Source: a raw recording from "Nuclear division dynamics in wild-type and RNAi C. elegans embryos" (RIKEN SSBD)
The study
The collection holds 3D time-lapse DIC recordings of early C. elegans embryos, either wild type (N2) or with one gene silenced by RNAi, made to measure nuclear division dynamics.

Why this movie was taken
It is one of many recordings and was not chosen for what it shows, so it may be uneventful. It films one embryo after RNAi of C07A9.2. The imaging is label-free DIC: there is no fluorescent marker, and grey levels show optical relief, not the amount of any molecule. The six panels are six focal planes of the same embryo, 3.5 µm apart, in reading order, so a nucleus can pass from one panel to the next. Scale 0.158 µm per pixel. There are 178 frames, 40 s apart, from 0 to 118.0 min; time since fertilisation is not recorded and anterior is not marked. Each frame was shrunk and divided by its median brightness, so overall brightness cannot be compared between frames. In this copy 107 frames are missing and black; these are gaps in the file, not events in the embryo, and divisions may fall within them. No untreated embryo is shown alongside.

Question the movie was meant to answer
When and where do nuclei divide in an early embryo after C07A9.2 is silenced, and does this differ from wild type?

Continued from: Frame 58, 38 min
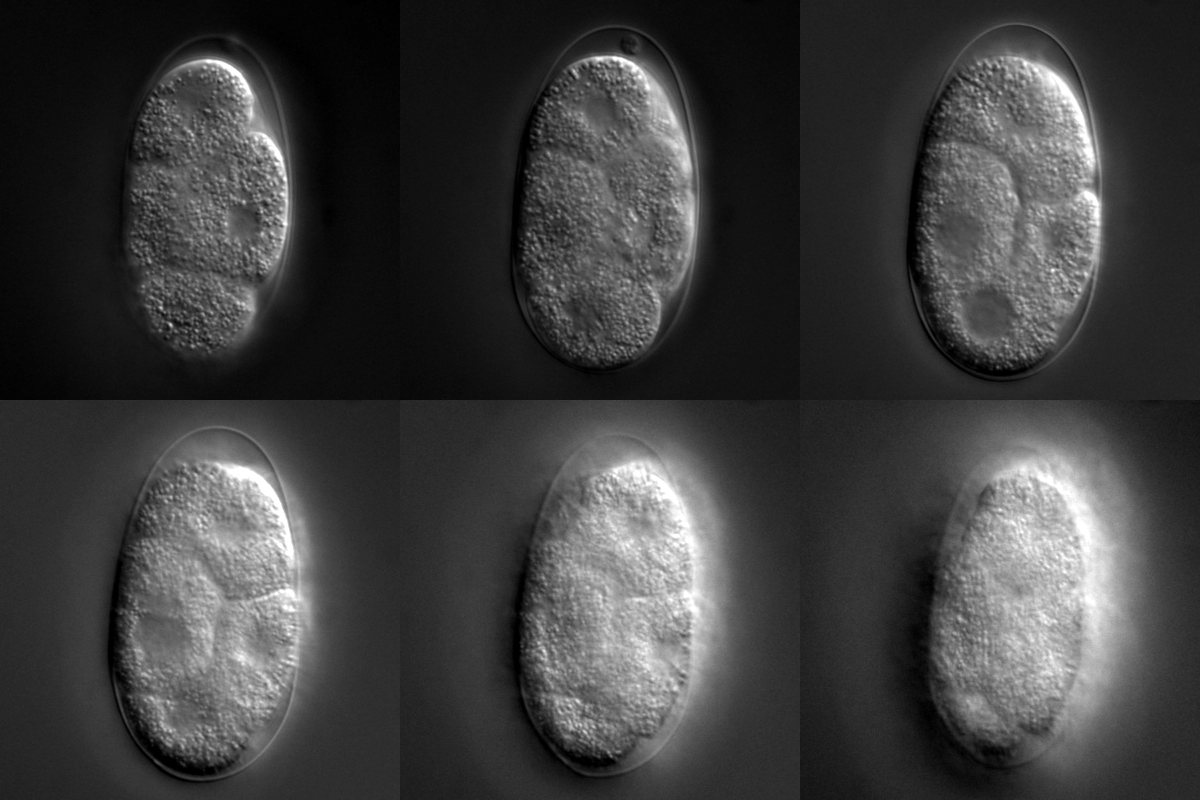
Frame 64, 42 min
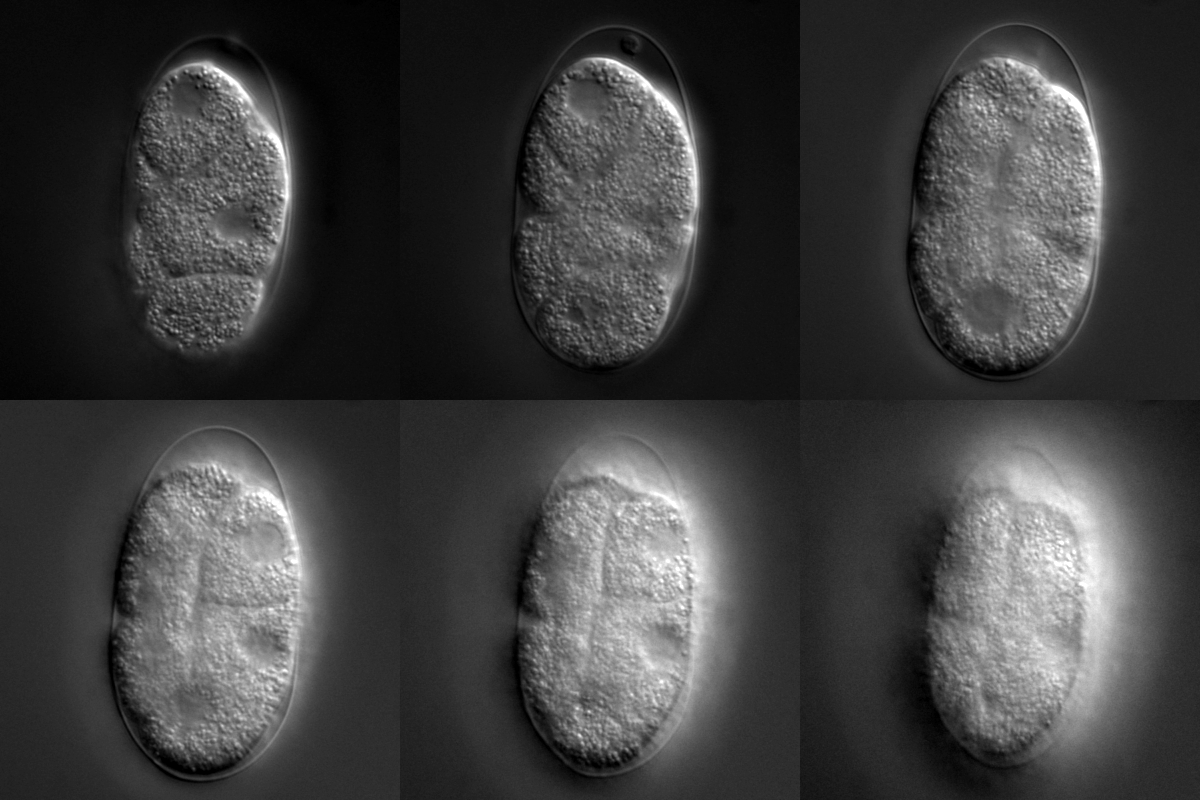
EMS is now dividing along the anterior–posterior axis, while the AB lineage has completed its third round. By 39–40 min EMS has squared off and lost its nuclear outline, leaving diffuse, streaky cytoplasm, which fits envelope breakdown and spindle assembly. By 42 min a notch pinches its ventral surface across several middle planes, consistent with a furrow separating anterior MS from posterior E; closure is not proven. In wild type, Wnt and related signals from P2 orient this spindle and polarise EMS so that E makes gut. The furrow's position suggests the spindle aligned correctly, though the signalling and fates cannot be seen.

The four AB daughters show nuclei again at separate depths, and ABal's lies anterior to ABar's, which strengthens the left–right skew reading. A new straight boundary in the deep planes separates ABar and ABpr from the ventral cells, probably as EMS stretches.

P2's nucleus remains but is softer, perhaps nearing mitosis. EMS trails the AB cells by about 4 min, so the order still looks normal.

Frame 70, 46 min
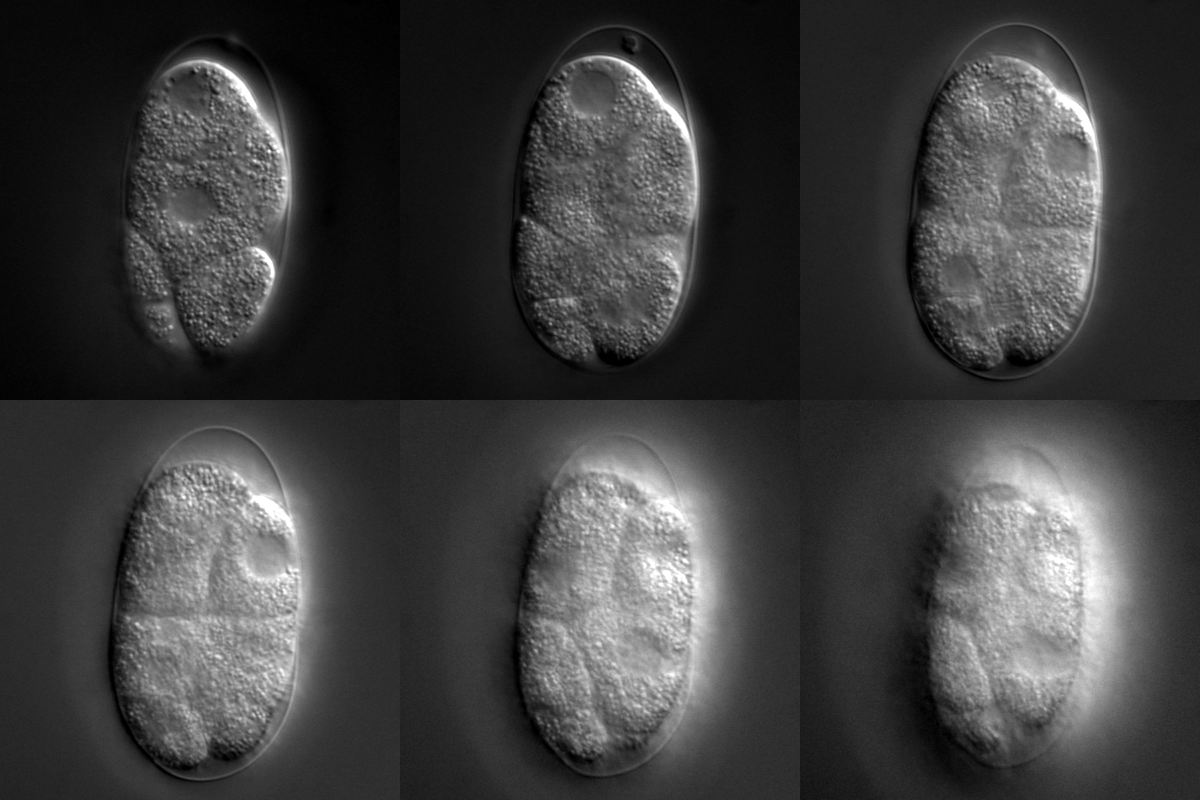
P2 is now dividing, taking the embryo to the eight-cell arrangement as soon as its furrow closes. Its nucleus broadens by 43 min and becomes a transverse granule-poor band by 44 min, consistent with envelope breakdown and a dorsoventral spindle. The posterior pole indents about a minute later and is deeply cleft by 46 min. The larger dorsal lobe is presumptive C; the smaller ventral lobe beside E is presumptive P3. In wild type, P2 reverses its polarity so that the germline daughter forms next to E. This layout fits that, although germline determinants cannot be seen.

MS and E are now separated by a clear boundary from 43 min, supporting completed EMS cytokinesis, and E's nucleus has re-formed by 46 min. The AB nuclei sharpen in interphase. ABpl's shifts steadily ventrally, probably reflecting that cell's normal ventral movement.

P2 trails EMS by about 4 min, and division order and asymmetry look normal. The embryo runs somewhat slowly, however: about 24 min separate the AB and P2 furrows, against about 20 min in wild-type recordings. Because the order is kept, a cooler slide could explain this as well as RNAi.

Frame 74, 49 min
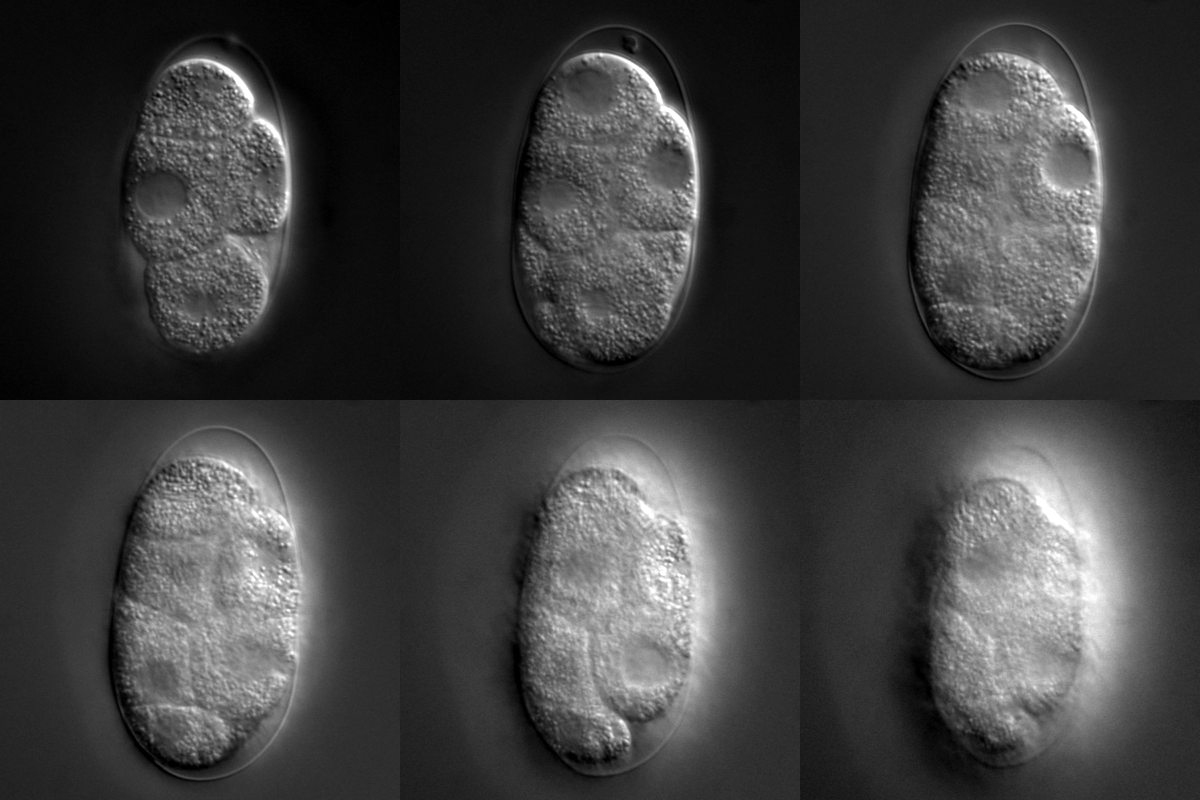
P2 has probably completed its division, giving an eight-cell embryo largely in interphase. P3 is now enclosed by a curved boundary in the middle planes, in place of the open cleft at 46 min. C has rounded up at the upper surface, and its small nucleus is distinct by 48–49 min, consistent with mitotic exit.

The embryo also seems to be rolling about its long axis. In the uppermost planes C and the ABpl nucleus move ventrally, while the presumptive ABar nucleus, on the dorsal side, rises toward the viewer and those of ABal and E sink deeper. The polar body stays put, so cells are turning within the shell. The ventral shift of ABpl noted earlier may therefore be partly this roll rather than migration alone.

Large, round AB nuclei, including presumptive ABpr's in the deep planes, show that the next AB division has not begun. About 13 min after the last AB mitotic entry, this is no clear delay.

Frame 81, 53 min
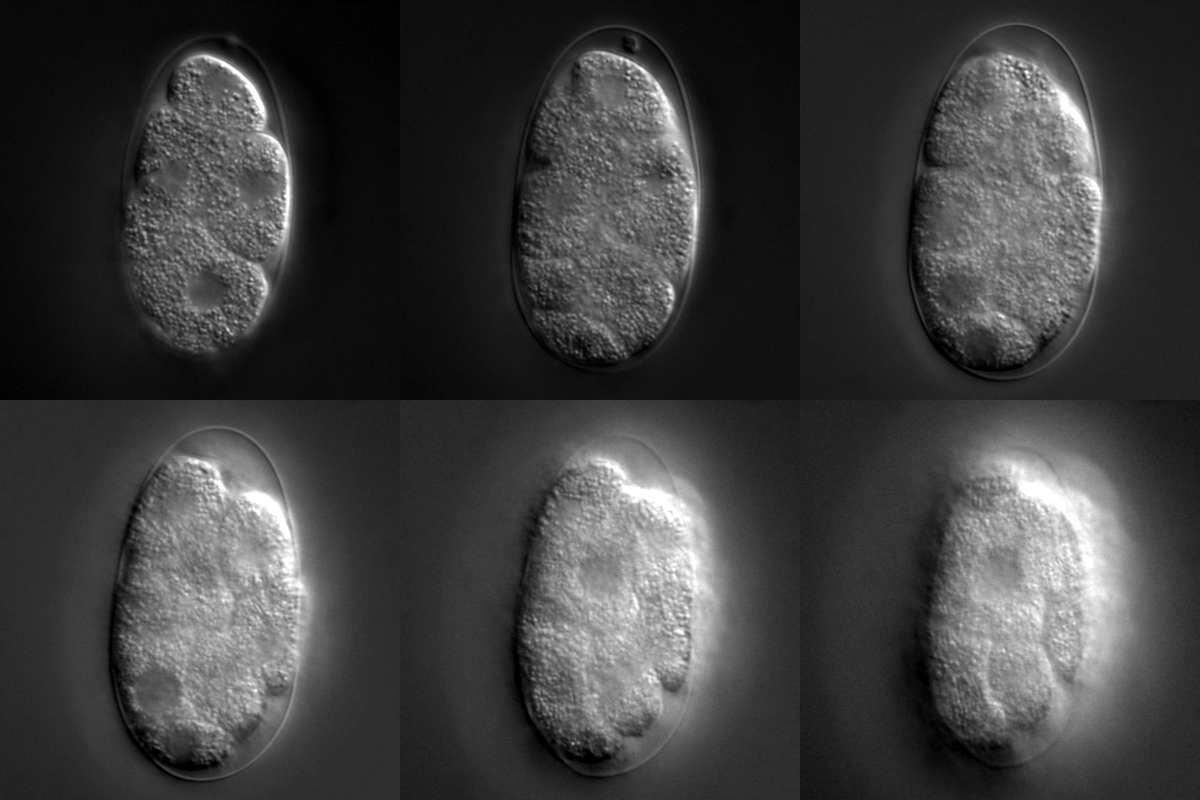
The AB lineage has entered its next synchronous mitosis, and the embryo is moving from eight cells toward twelve. The AB nuclei are still round shortly after 49 min, but by 52 min they have lost their smooth outlines, leaving small clear patches that fit envelope breakdown and spindle asters; chromosomes are not resolved. By 53 min the AB cells have changed shape: the anterior end is deeply cleft into two lobes, and presumptive ABpr, on the dorsal side deep in the embryo, has become separate lobes. This fits anaphase to cytokinesis, although some notches may be older cell borders exposed by rounding, so not every furrow is proven.

C, E and presumptive MS keep round nuclei, with C's now larger and crisper, so these cells remain in interphase while AB divides. In wild type, too, the AB cells cycle faster than these sisters. About 15–16 min separates this division from the last, much like the previous interval. Two such cycles have taken 32 min since AB furrowed, about 4 min longer than in wild-type recordings, so synchrony is kept but the pace is slightly slow. Temperature could cause that as easily as loss of C07A9.2.

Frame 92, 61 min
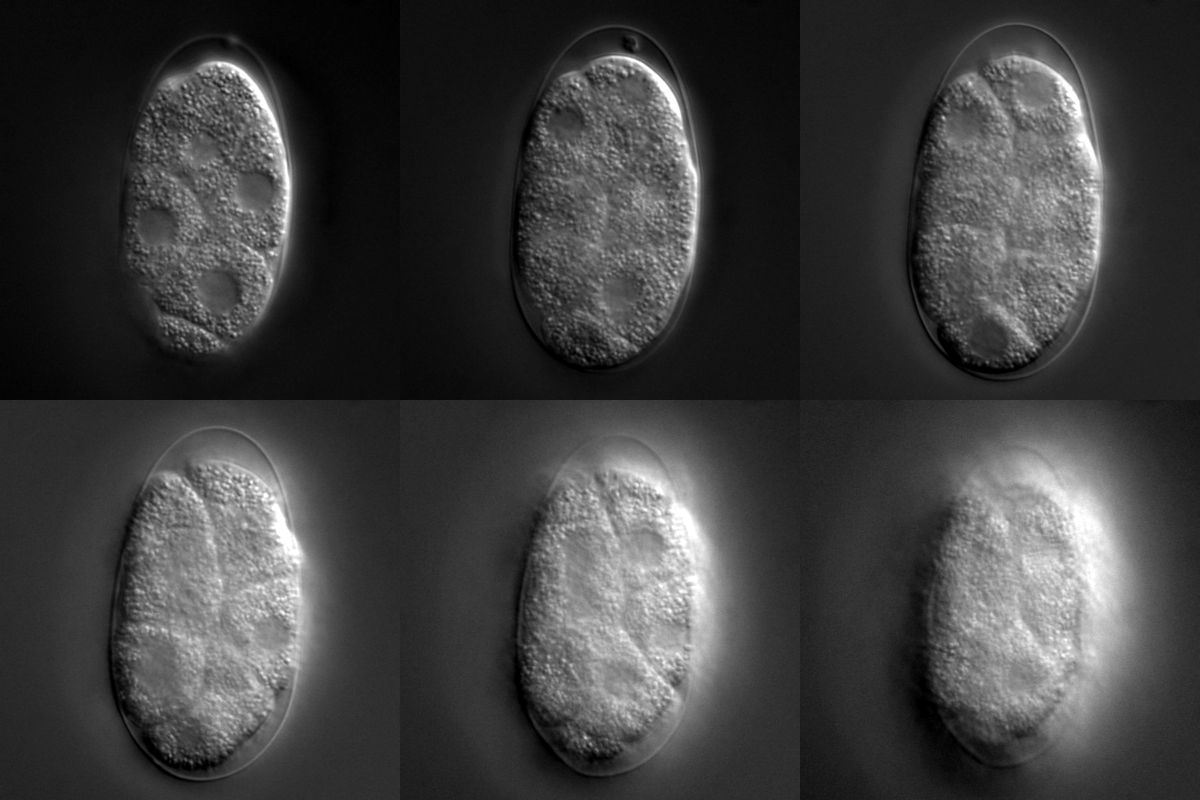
The AB cells have completed their fourth round of division and returned to interphase, giving an embryo of roughly twelve cells. Small AB nuclei are already re-forming by 55 min, about 2 min after the cells cleaved, and by 61 min they have swollen into large, smooth discs. Several lie in the uppermost plane and a pair sits side by side at the anterior end, so re-formation was again nearly synchronous. The deep anterior clefts have flattened into straight cell borders, as expected when mitotic rounding ends and adhesion widens the contacts.

C and P3 remain undivided, each with a distinct round nucleus. P3's boundary now appears in the uppermost plane too, probably because it has settled beneath C. Presumptive MS, in the deeper middle planes, has an elongated, granule-poor zone without a crisp nuclear outline, and E's nucleus has blurred. Both may be entering mitosis, MS perhaps first, as in wild type, though no furrow proves it. The lineage order therefore still shows no RNAi effect.

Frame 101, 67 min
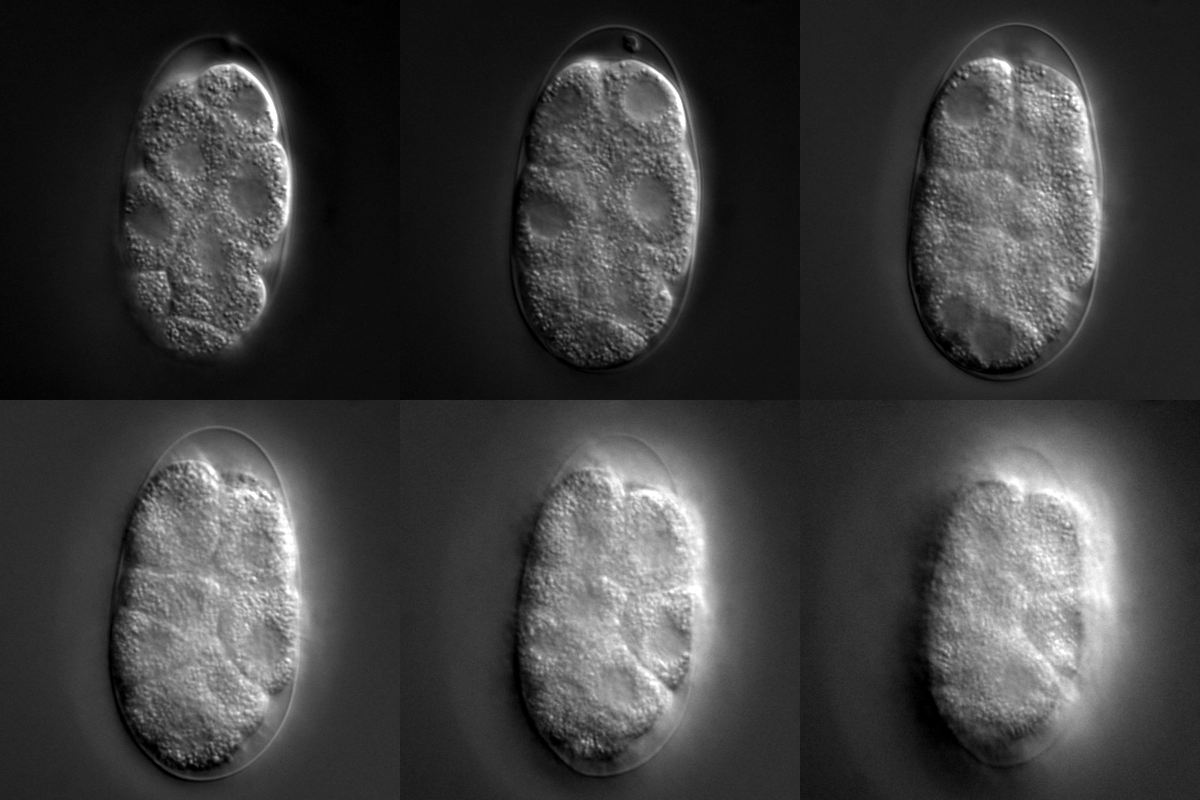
C has entered mitosis, while the AB cells are still in interphase and P3 is undivided. Between 61 and 65 min C rounds up, a cleft opens around it and its nucleus broadens. By 67 min the nuclear outline is gone, leaving an elongated, streaky granule-poor zone, and the dorsal surface bulges and dents. This fits envelope breakdown, spindle assembly and perhaps early furrowing, but no boundary yet separates two daughters.

MS and E have both probably divided between 61 and 64 min. New crosswise boundaries cut the long profile of presumptive MS in the deeper middle planes, and by 67 min two nuclei lie one behind the other there. On the ventral posterior side, two small nuclei, presumptive Ea and Ep, replace the single blurred nucleus of E by 65 min, and a small granular cell emerges ventral to C. C following MS and E and preceding P3 matches the wild-type order.

The AB nuclei stay large and round, although notches between their cells deepen, so this is reshaping rather than division. About 13 min have passed since the last AB furrows. AB cycles lengthen in wild type too, so this alone is not an RNAi delay.

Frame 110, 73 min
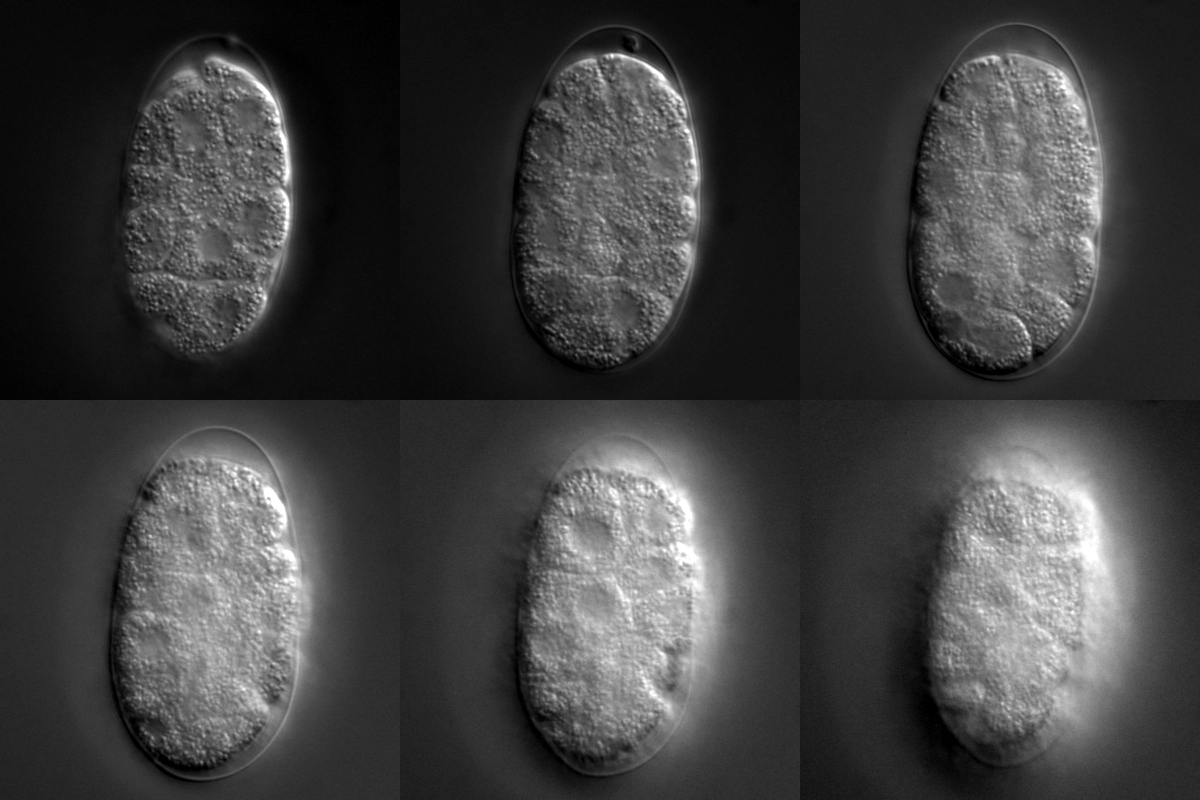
The AB lineage is now going through its fifth round of division, which would bring the embryo to about 24 cells. At 71 min the large, smooth AB nuclei of 67 min have gone while the two anterior lobes are still undivided, with streaky clear zones that fit spindles. By 73 min notches and new borders cut these lobes, so cytokinesis is under way. The sharpest nuclei left in the middle and deep planes belong mostly to the presumptive MS and E daughters, which stay in interphase. About 19 min separates this round from the last, against about 16–17 min in wild-type recordings; AB cycles are expected to lengthen, but this embryo remains a little slow.

C has divided: by 71 min two small nuclei lie one in front of the other in the upper planes where its streaky zone was, with a border between them.

P3 now appears to be in mitosis. Its round nucleus has become an elongated granule-poor zone within a bulging cell, consistent with envelope breakdown and spindle assembly, but no furrow separates D from P4. In wild type, too, P3 divides after C and this AB round, so the order still shows no RNAi defect.

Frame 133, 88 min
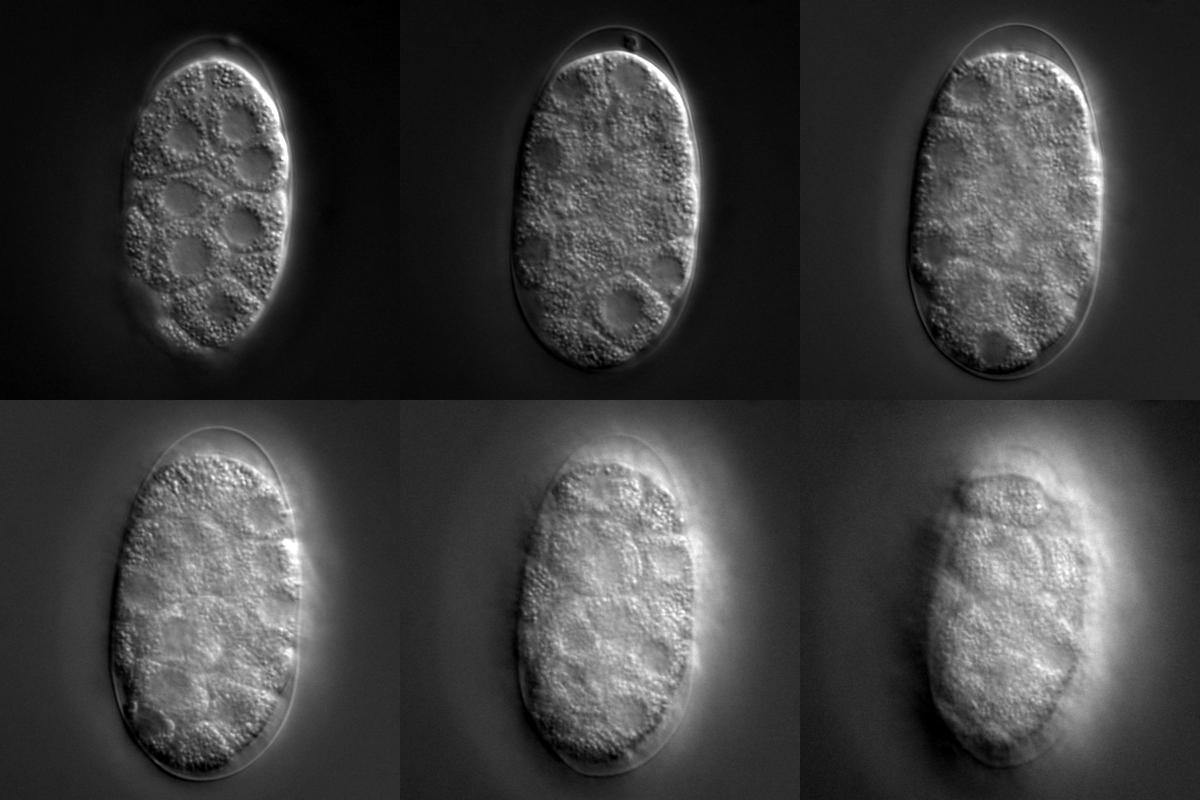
The embryo is now mostly in a long interphase, with the AB cells enlarging their nuclei rather than dividing. Small AB nuclei re-form from 74 to 77 min and swell steadily, until at 88 min seven large, smooth nuclei, mostly AB, fill a tight mosaic in the uppermost plane. The surface has also smoothed, probably as post-mitotic cells flatten against their neighbours. Some 15 min pass without a clear new AB mitosis. In wild-type recordings, the next round starts about 23–25 min after this one, so this gap alone is not a delay.

P3 has probably divided: from 74 min two small bulging cells at the posterior pole replace its single profile, fitting D and P4, though which is which is unclear. The posterior C daughter keeps its place, and its nucleus grows larger and crisper.

MS descendants seem to be the exception to the interphase. Two nuclei lie one behind the other in the anterior deep planes from 73 min and broaden by 83 min; at 88 min large rounded cells with granule-poor centres and no crisp nuclei occupy that region, consistent with MSa and MSp mitosis. Two posterior ventral nuclei, presumptive Ea and Ep, stay round and intact. In wild type these cells begin moving inward around now, but theirs have barely moved: about 10 µm from the ventral surface at 82 min and 11–12 µm at 88 min.

